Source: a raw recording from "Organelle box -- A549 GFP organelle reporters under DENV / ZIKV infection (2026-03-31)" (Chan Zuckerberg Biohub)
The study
Live A549 human lung adenocarcinoma cells, each well carrying one GFP-tagged organelle marker, were imaged in 3D every 6 h on a spinning-disk confocal in two uninfected wells, one Dengue well and one Zika well. The collection allows organelle and cell appearance to be compared across conditions.

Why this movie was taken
It is one of 9 fields from Zika well D5 with this marker, not chosen for what it shows. Left: GFP-tagged CLTA, marking clathrin-coated vesicles, as a maximum projection that may not span the full cell depth (gamma 0.7; brightest parts can saturate). Right: one plane of label-free phase, same field. 0.352 µm per pixel, each panel about 210 µm wide. Four frames, at 0, 6, 12 and 18 h after the first; filming began an unspecified few hours after virus was added, dose not given. No channel reports which cells are infected. Cells can move, divide or detach unseen between frames. No correction for bleaching, drift or focus; contrast is fixed across the related movies. Fields of one well may overlap and are not independent replicates.

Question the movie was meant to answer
Over 18 h in a Zika-infected well, do the distribution and brightness of the CLTA signal, and the shape, number and arrangement of the cells, change or stay the same, and how do they compare with the uninfected and Dengue wells?

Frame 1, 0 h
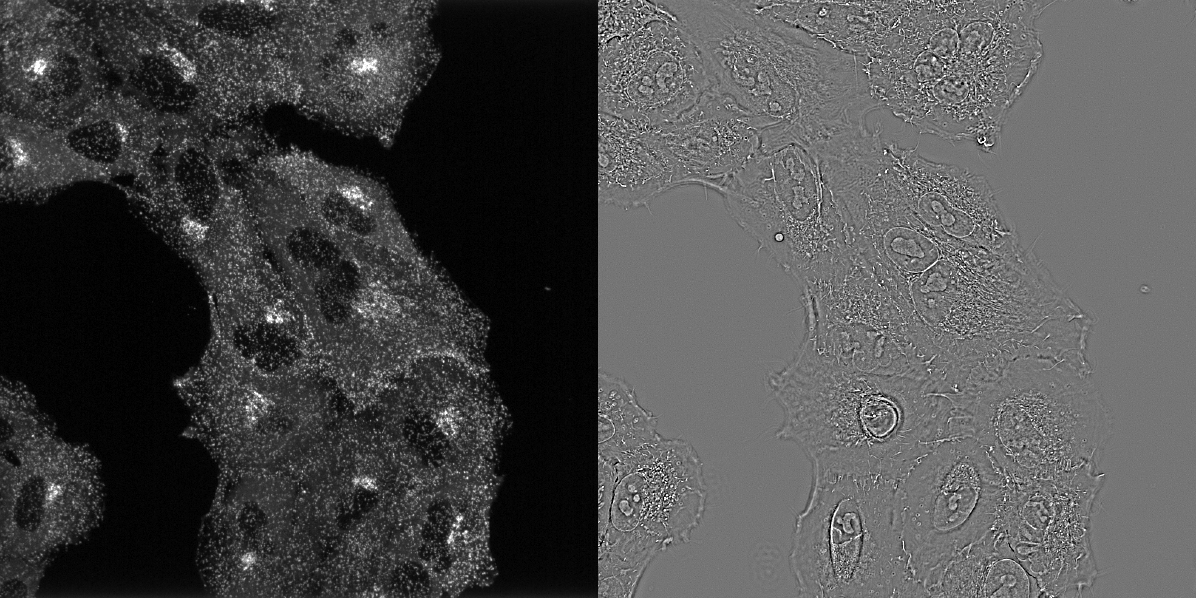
These A549 lung carcinoma cells are running ordinary clathrin traffic, with no obvious sign yet of viral damage. Clathrin light chain A belongs to the triskelions that assemble into coats, bud vesicles and are then stripped back to a soluble pool. From other work, coats at the plasma membrane internalise receptors, while those on the trans-Golgi network and endosomes sort cargo such as lysosomal enzymes. CLTA fits that division here: fine puncta are scattered across each cell, probably mostly surface pits and small endosomal carriers, and a dense cluster beside many nuclei, typically 3.7 times brighter than the cytoplasm around it, probably marks the trans-Golgi and recycling region. The haze between puncta fits unassembled clathrin; nuclei are dark, and puncta over them probably lie above or below in the projection.

The cells form flat, cohesive islands with broad free edges. One cell facing the narrow gap between islands carries about four nuclear outlines in a horseshoe around a single CLTA cluster, so it is either multinucleate or has one deeply lobed nucleus. Another holds a sharply outlined round body, about 14 µm wide, over a CLTA-dark area, which is most likely its nucleus, rounded up; uninfected cells also show sharply outlined nuclei.

Zika is known to enter through clathrin-coated pits (PMC6500006), replicate on ER membranes and leave via the Golgi, so the experiment asks whether infection later disturbs this machinery or the cells themselves. Entry may already have happened, and nothing here shows which cells are infected; this frame is a baseline for the field, not a pre-infection state.

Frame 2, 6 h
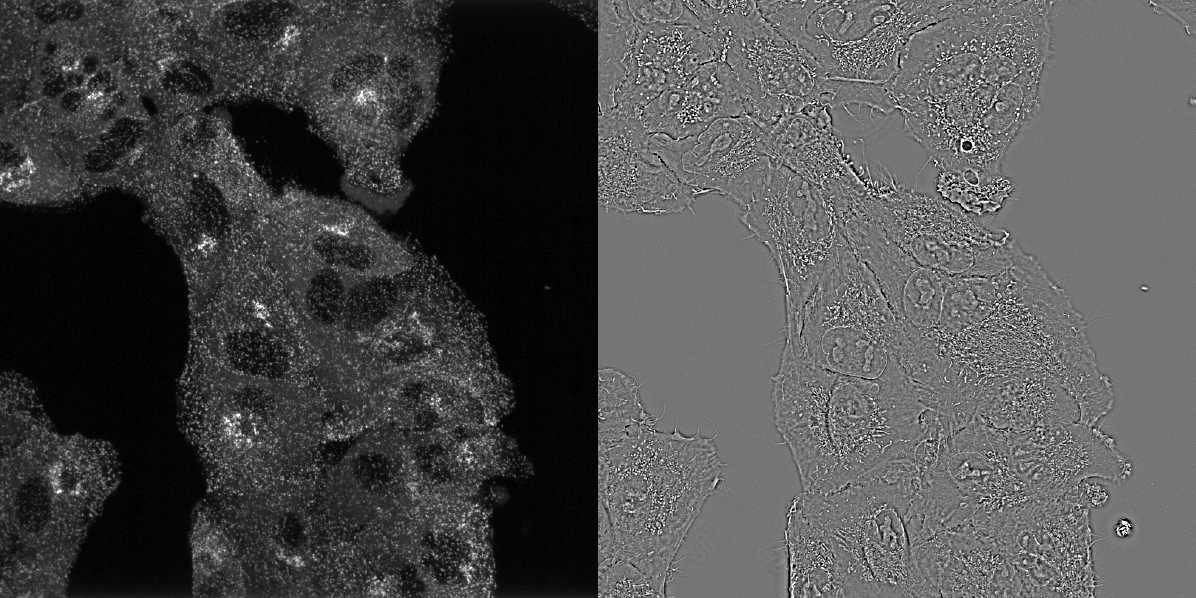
The perinuclear clathrin compartment is starting to open out while the cells remodel their edges. CLTA puncta remain dispersed and overall brightness has barely changed, but the typical cluster has fallen from 3.7 to 3.0 times the cytoplasm around it. In the small detached group, a cluster that was compact at 0 h now forms a broken ring around a round, CLTA-poor zone roughly 8 µm across beside the nucleus. Uninfected fields lose less contrast over the same interval. A growing organelle mass could be pushing the Golgi region aside. Zika builds ER-derived, toroidal replication compartments beside the nucleus, with Golgi at their core and edge, in astrocytoma cells (PMC8699624), but no viral marker is present here.

The multinucleate-looking cell has pushed a lobe across the gap. Its outer rim carries diffuse CLTA but almost no puncta, and phase shows it crumpled. This fits a ruffling rim that admits soluble clathrin while its dense actin probably keeps coats out; spontaneous A549 motility could explain it.

In the upper-left group, where one oval nucleus lay at 0 h, two sets of small, round CLTA-free spaces now surround separate punctate clusters, apparently either side of a cell border. At least one has a nuclear-like outline and core, so lobed or fragmented nuclei, perhaps in daughters of a division that went unseen, are likelier than vacuoles. Lobed nuclei also occur in uninfected cells.

The sharply outlined round body seen earlier is gone, and what appears to be the same cell shows an oval nucleus, so the change was temporary.

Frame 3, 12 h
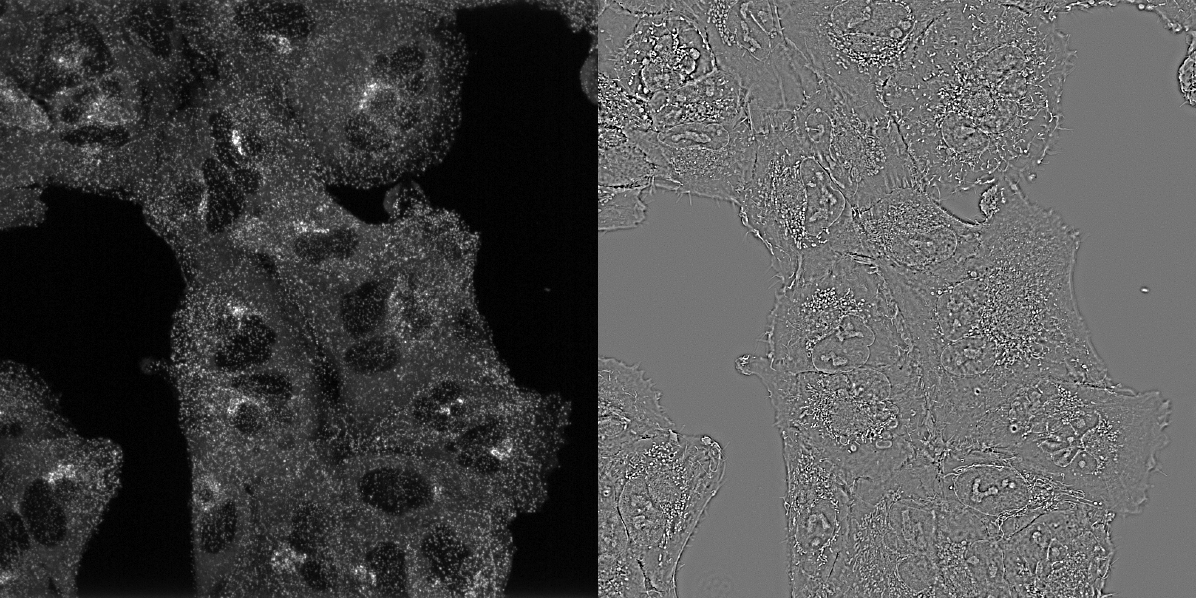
In several cells the perinuclear clathrin now bends around a round zone beside the nucleus instead of filling one compact spot, while the islands close the gap between them. In the detached group, one nucleus is indented by a rounded zone, CLTA lies along the zone's outer edge, and phase granules, probably mitochondria and vesicles, crowd around it. Two cells on the facing margin of the main island show similar arcs, around zones roughly 6 to 10 µm across. Other clusters stay compact. Indented nuclei and displaced organelles fit the juxtanuclear replication masses known from Zika-infected cells, including A549 (PMC8699624, PMC13288479), but an aggresome or enlarged endosomes could look alike.

The multinucleate-looking cell that reached across the gap has lost its lobe and now has a rounded, punctate margin, while its neighbours have filled most of the opening. A small CLTA-positive protrusion remains on the facing edge, either a new ruffle from the lower cell or a remnant of the retracted lobe. At the right free edge, a cell has spread a broad lamella that does contain puncta, unlike the earlier rim.

A closely paired set of nuclei, probably in one binucleate cell, has rearranged, with its loose CLTA cluster still alongside.

Phase shows coarse, rounded structures in an upper-left cell, perhaps vacuoles; infection or ordinary stress could produce them. A rounded cell has appeared at the far right edge, dividing, detaching or simply passing. Puncta remain abundant, so no field-wide viral damage is evident.

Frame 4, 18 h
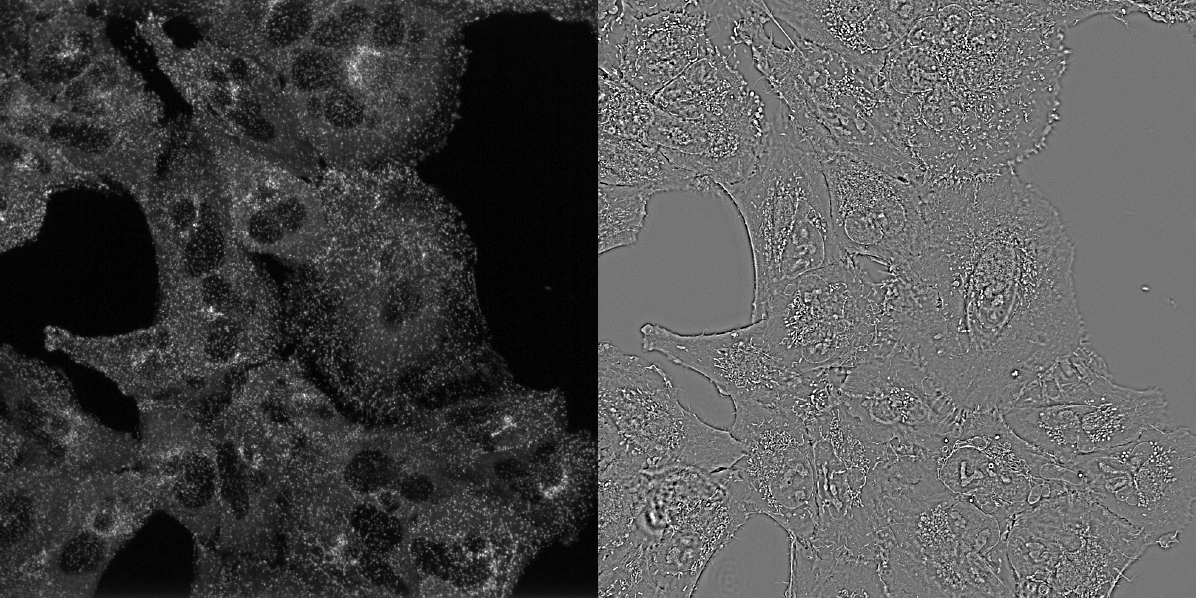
The perinuclear clathrin compartment has loosened across much of the field while the cells bridge the gaps between islands. The typical cluster is now only 2.5 times brighter than the cytoplasm around it, down from 2.9 at 12 h, and a CLTA ring still surrounds a clear zone in the detached group. Uninfected fields at this time hold 3.2 to 3.5, whereas another Zika field and a Dengue field have also fallen to 2.5. Scattered puncta thin only slightly, as they do without virus, so the change is centred on the Golgi and recycling region, not on surface coats. Flavivirus remodelling of the cell centre is a plausible cause, but infected cells are not marked.

The lower-left cells now meet the main island, and a neighbouring cell has extended a tapered arm with a punctate, knobbed tip into space that was empty at 12 h. The small knob on this edge at 12 h may have been its precursor. The gap below the multinucleate-looking cell has closed, but a cleft has opened in the upper-left group, so cell contacts are turning over rather than simply accumulating.

Where the paired nuclei lay at 12 h, a very flat cell now shows one sharply outlined nucleus and no compact cluster; whether it is the same cell is unclear.

The upper-left coarse structures are no longer distinct, but a lower-left cell now bears coarse, refractile ones: vacuoles or overlying material. There is no field-wide rounding or loss.

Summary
These A549 cells keep a two-part clathrin system. CLTA-bearing coats form dispersed puncta, probably surface pits and small carriers, while perinuclear clusters probably mark the trans-Golgi and recycling region. From other work, coats assemble, bud and disassemble within minutes, so frames 6 h apart show the standing distribution, not individual events.

At 0 h, the cells formed cohesive islands with bright, compact clusters beside many nuclei. By 6 h, a multinucleate-looking cell had pushed a ruffling, puncta-poor lobe into a gap, and some clusters had begun to open into rings. By 12 h, that lobe had withdrawn, neighbours had filled most of the gap, and in several cells CLTA curved around a round, CLTA-poor zone beside the nucleus. By 18 h, the lower-left cells met the main island, an arm had extended into open space, a cleft had opened in the upper-left group, and most clusters were loose. Puncta stayed abundant, and there was no widespread rounding or loss.

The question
The movie, set beside other fields, answers this partly. Mean CLTA brightness in the cells falls by 18% over 18 h, but uninfected fields fall by 17 to 21%, and the density of puncta declines equally everywhere; bleaching or flattening could explain both. The perinuclear clusters differ. Their typical contrast over nearby cytoplasm drops here from 3.7 to 3.0, 2.9 and 2.5. A second Zika field and a Dengue field also end at about 2.5 (falls of 31 to 35%), whereas three fields from two uninfected wells end at 3.2 to 3.5 (falls of 17 to 21%). Cells spread in every well: they cover 57% of this field at 0 h and 75% at 18 h. Lobed nuclei and sharply outlined nuclei also occur without virus. Cell number is unresolved because cells cross the field edges and divisions could be missed. The loosening goes with the virus wells, but there is one well per virus, few fields and no infection marker, so it cannot be assigned to Zika in any one cell.

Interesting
1. Perinuclear CLTA loosens more in the virus wells than in uninfected ones. I am fairly sure of the difference in these fields and unsure of the cause: Golgi or endosome dispersal through infection, or a difference between wells. Golgi dispersal has been reported late in Dengue and Zika infection (PMC8648732). Test with trans-Golgi and viral envelope or NS3 staining, full-depth stacks and replicate wells.

2. In several cells CLTA arcs around a round juxtanuclear zone 6 to 10 µm wide, with the nucleus indented in one. This fits the replication compartments that Zika and Dengue build there, which gather Golgi at their core and edge in astrocytoma cells (PMC8699624) and cluster at the microtubule-organising centre in Zika-infected A549 cells (PMC13288479). I am moderately sure of the arrangement; its viral origin is a guess. Test with double-stranded RNA, ER and centrosome labels.

3. The cell at the gap appears to have several nuclei, or one lobed nucleus, around a shared CLTA cluster from 0 h onward. Failed cytokinesis or fusion could produce this, with pooled centrosomes gathering one Golgi region. Its presence in the first frame means its origin was not filmed. Test with DNA, membrane and centrosome labels.

4. Cell extensions differ in clathrin content: the ruffled 6 h rim has about 3 puncta per 100 µm², whereas the 12 h lamella and 18 h arm have about 20. The rim's diffuse CLTA is brighter than the lamella's, so thinness does not explain the lack of puncta; dense, newly built actin might. This is tentative, since different cells are compared. Test with minute-scale TIRF of CLTA and actin.

